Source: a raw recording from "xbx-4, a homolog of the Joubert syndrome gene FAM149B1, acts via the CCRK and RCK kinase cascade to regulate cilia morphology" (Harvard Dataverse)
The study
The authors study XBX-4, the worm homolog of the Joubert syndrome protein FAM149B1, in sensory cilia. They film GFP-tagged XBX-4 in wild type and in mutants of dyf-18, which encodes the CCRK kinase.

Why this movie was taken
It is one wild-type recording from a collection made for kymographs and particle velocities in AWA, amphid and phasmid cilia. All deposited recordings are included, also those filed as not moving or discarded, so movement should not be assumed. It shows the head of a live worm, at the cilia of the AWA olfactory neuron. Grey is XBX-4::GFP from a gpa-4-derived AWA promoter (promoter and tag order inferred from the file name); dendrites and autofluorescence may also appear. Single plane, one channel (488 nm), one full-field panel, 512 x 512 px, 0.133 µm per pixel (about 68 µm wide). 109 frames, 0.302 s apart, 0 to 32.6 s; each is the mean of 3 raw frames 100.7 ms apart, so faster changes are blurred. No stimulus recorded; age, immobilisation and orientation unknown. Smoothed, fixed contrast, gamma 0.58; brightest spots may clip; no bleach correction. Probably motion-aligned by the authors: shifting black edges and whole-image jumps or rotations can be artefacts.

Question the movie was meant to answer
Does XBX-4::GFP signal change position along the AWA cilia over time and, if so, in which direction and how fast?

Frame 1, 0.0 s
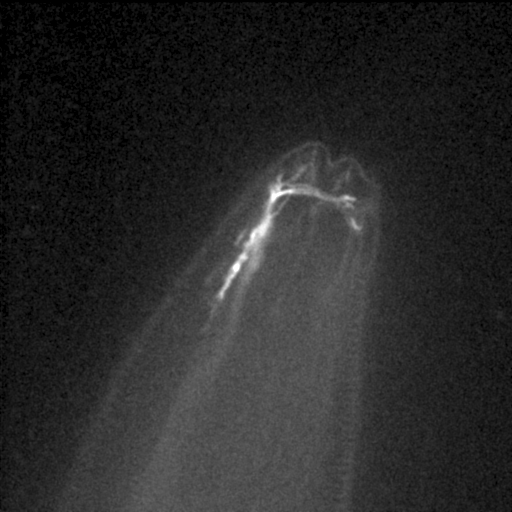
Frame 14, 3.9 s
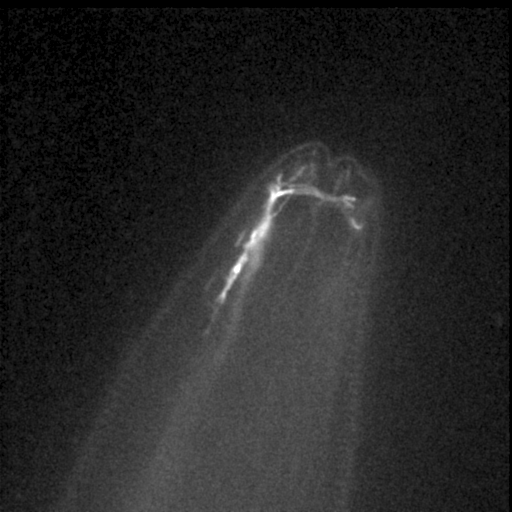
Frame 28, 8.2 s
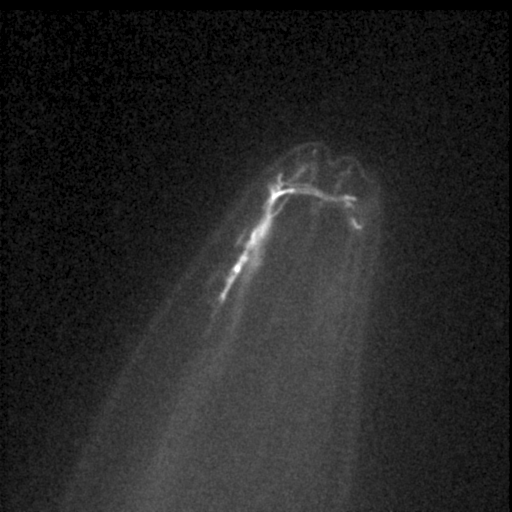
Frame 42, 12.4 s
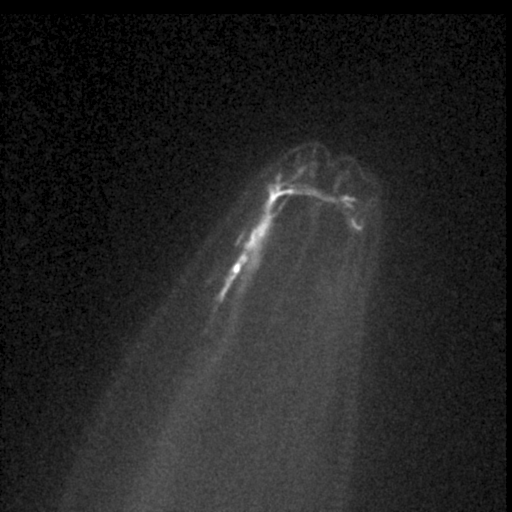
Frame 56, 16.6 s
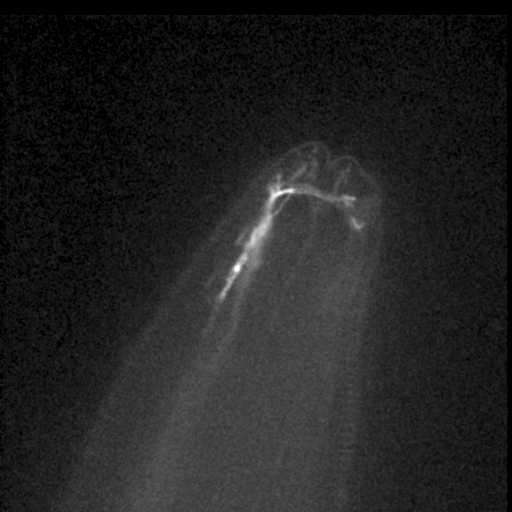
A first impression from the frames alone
Small forward-moving XBX-4 fraction on a large standing pool, with no detectable return. The notes report intensity fluctuations of a few per cent running toward the branches at about 1.1 µm/s in every interval except one, with no rearward stream. The stills show only a smooth, standing stalk, so the claim rests on that time-series analysis. Forward-only visibility could mean that XBX-4 returns in smaller pieces, diffuses back, or is released near the branch point. Low contrast could also hide retrograde trains. Riding on IFT is likely from speed and direction, but no IFT marker is present.

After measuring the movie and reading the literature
Ciliary protein moves mostly forward; weak return possible
In a worm smell neuron, a small part of the protein XBX-4 really does travel forward along the cilium and any return traffic is clearly weaker, but this movie cannot show that the return is absent, and faint return streaks can be seen in one mutant recording.

XBX-4, the worm homolog of a Joubert syndrome protein, forms a bright, steady pool in the AWA cilium. The first reader claimed that a small part runs forward, toward the branches, and that none is seen coming back.

What cannot be tested: there is no IFT or dynein marker, no bleaching and no raw 100 ms frames. The carrier and the return route are inference.

The forward part is seen. After correction for fading, sway and brightness, streaks run from the front stalk through the bend, with correlation 0.11 forward and zero backward. Forward exceeds backward in 8 of 8 intervals, barely so in one, and in 7 or 9 of 10 blocks depending on the speed band. Cuticle, body, lip and parallel lines lack it, and it ignores residual jitter. Smoothing and averaging have no direction, so they could not produce it, though they blur fast return trains. Speed is about 0.9-1.4 µm/s with wide error.

Forward motion is clear in 3 of 5 other movies: 0.5 µm/s in wild type 048, 0.6 in dyf-18_025, and 0.7 rising to 1.7 in dyf-18_014. It is weak in wild type 071 and unclear in 070.

The return is the interesting half. I accepted return streaks in only 1 of 6 movies, the distal cilium of dyf-18_014, and in 0 of 4 wild type. They are visible as crossing lines and in the direction-filtered signal, but the strict unfiltered test does not call them, so they are fainter than I first thought, probably below 0.3 of the forward signal.

I added return trains scaled to each movie's own forward signal. Equal return would have been found in every line tested, so forward dominance is real. In the main movie a return at 0.8 of forward is excluded; at 0.57 it is found if fast and missed if slow; at 0.3 it is nearly always missed. Wild type 048 and dyf-18_025 give somewhat tighter limits at slow speeds. So the data show mostly-forward traffic, not one-way traffic.

The best account is ordinary intraflagellar transport of XBX-4 over a standing pool, with weak return below the limit. True one-way carriage in wild type is not excluded, at about 0.15.

The deposit record says the authors measured XBX-4::GFP movement and velocities in both genotypes, so the forward motion is theirs; their paper could not be opened. The nearest paper I opened scores anterograde IFT in the AWA stalk with OSM-6. What may be left is only the limit on return and one faint mutant example. Interest is low; a two-colour wild-type recording with an IFT-dynein marker would raise it.

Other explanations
1. XBX-4 leaves mainly by diffusion or release, with no return trains in wild type. For: none seen in 0 of 4 wild type; in wt_048 a 0.6 µm/s return at 0.57 of forward is excluded, and in dyf-18_025 one at 0.4 is excluded at 0.6-1.2 µm/s. Against: streaks in dyf-18_014; returns below 0.3 or fast ones are poorly excluded in most lines. Likelihood about 0.2.
2. Alignment, sway, smoothing, averaging or worm-movement artefact. Against: absent on cuticle and parallel lines, survives with and without sway regression, uncorrelated with jitter. The 0.8 px smoothing and 3-frame mean have no direction (inference), and they blur fast return trains more than slow forward ones. Alignment was done before deposit and cannot be undone here. Likelihood about 0.03.
3. Membrane flow or vesicles rather than IFT. The speeds fit kinesin-2 (established knowledge) but no marker is present. Likelihood about 0.1.
4. Direction reversed, with the base at the far end. Unlikely from stalk-to-branch anatomy; about 0.03. The second process in dyf-18_025 has a stream at 1.3 µm/s toward the tail, backward if its base is posterior. I read it as anterograde in a recurved cilium like that of dyf-18_014; this is inferred, and it is not counted either way.
5. The dyf-18_014 streaks are a filtering or frame-rate artefact. Leakage inflates the score, but the crossing lines are visible unfiltered. Likelihood about 0.15.

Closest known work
Nearest paper opened: PMC11593760 (passages). IFT is scored in the AWA proximal stalk with OSM-6::split-GFP, and its S2 Table caption reports anterograde movement in the AWA stalk. Same cilium region and anterograde scoring; different cargo, no XBX-4.
PMC8692433 (Maurya & Sengupta 2021; tried, not readable): the same movies and, by the record, the same movement. Whether it gives the direction split is unknown.
PMC11043347 (passages): in worm phasmid cilia, tubulin docks on anterograde trains and also diffuses. The same kind of carriage; different protein and neuron.
PMC3555793 (read in full): IFT at about 0.4 µm/s both ways in IMCD3 cells; MOK knockdown raises anterograde speed only. No XBX-4.
PMC13126320 (passages) and PMC9391949 (passages): xbx-4 behaviour and dyf-18/AWA morphology; no transport data in the passages read.
PMC3112216 (abstract only): IFT-dynein carried to the tip as anterograde cargo.
Left as possibly new: only the upper limit on return trains in AWA stalks, and the faint return streaks in one dyf-18 cilium; either may be in the unread paper.

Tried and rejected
- My first estimate, that a return at 0.57 of forward would usually be missed here, was tested and narrowed: true at 0.6-1.2 µm/s (0 of 6 found), false at 2.4 µm/s (6 of 6 found).
- An absolute-amplitude injection: 6% trains always found, 4% in 50-100% of runs, 3% in 19-31%, 2% never.
- Fourier forward/backward ratios without sway removal ran from 1.2 to 2.0, not discriminating.
- Equal forward and backward peaks in the wt_071 stalk: the backward peak came from the second half and fell to 0.02 after frames were equalised, forward 0.09.
- Filtered backward residue above the shuffle null in the main movie (0.143 against 0.135; 0.288 against 0.230), and in wt_048 and both dyf-18_025 lines (0.136-0.144 against 0.07-0.09): not accepted, since filtering leaks standing noise and none of the unfiltered backward values passes threshold. The same caution applies to dyf-18_014, accepted only because streaks are visible by eye.
- dyf-18_014 inner branch had peaks both ways (0.135 forward, 0.055 backward); not pursued.
- wt_070 stalk, wt_048 outer branches and dyf-18_025 line A: no clear direction.

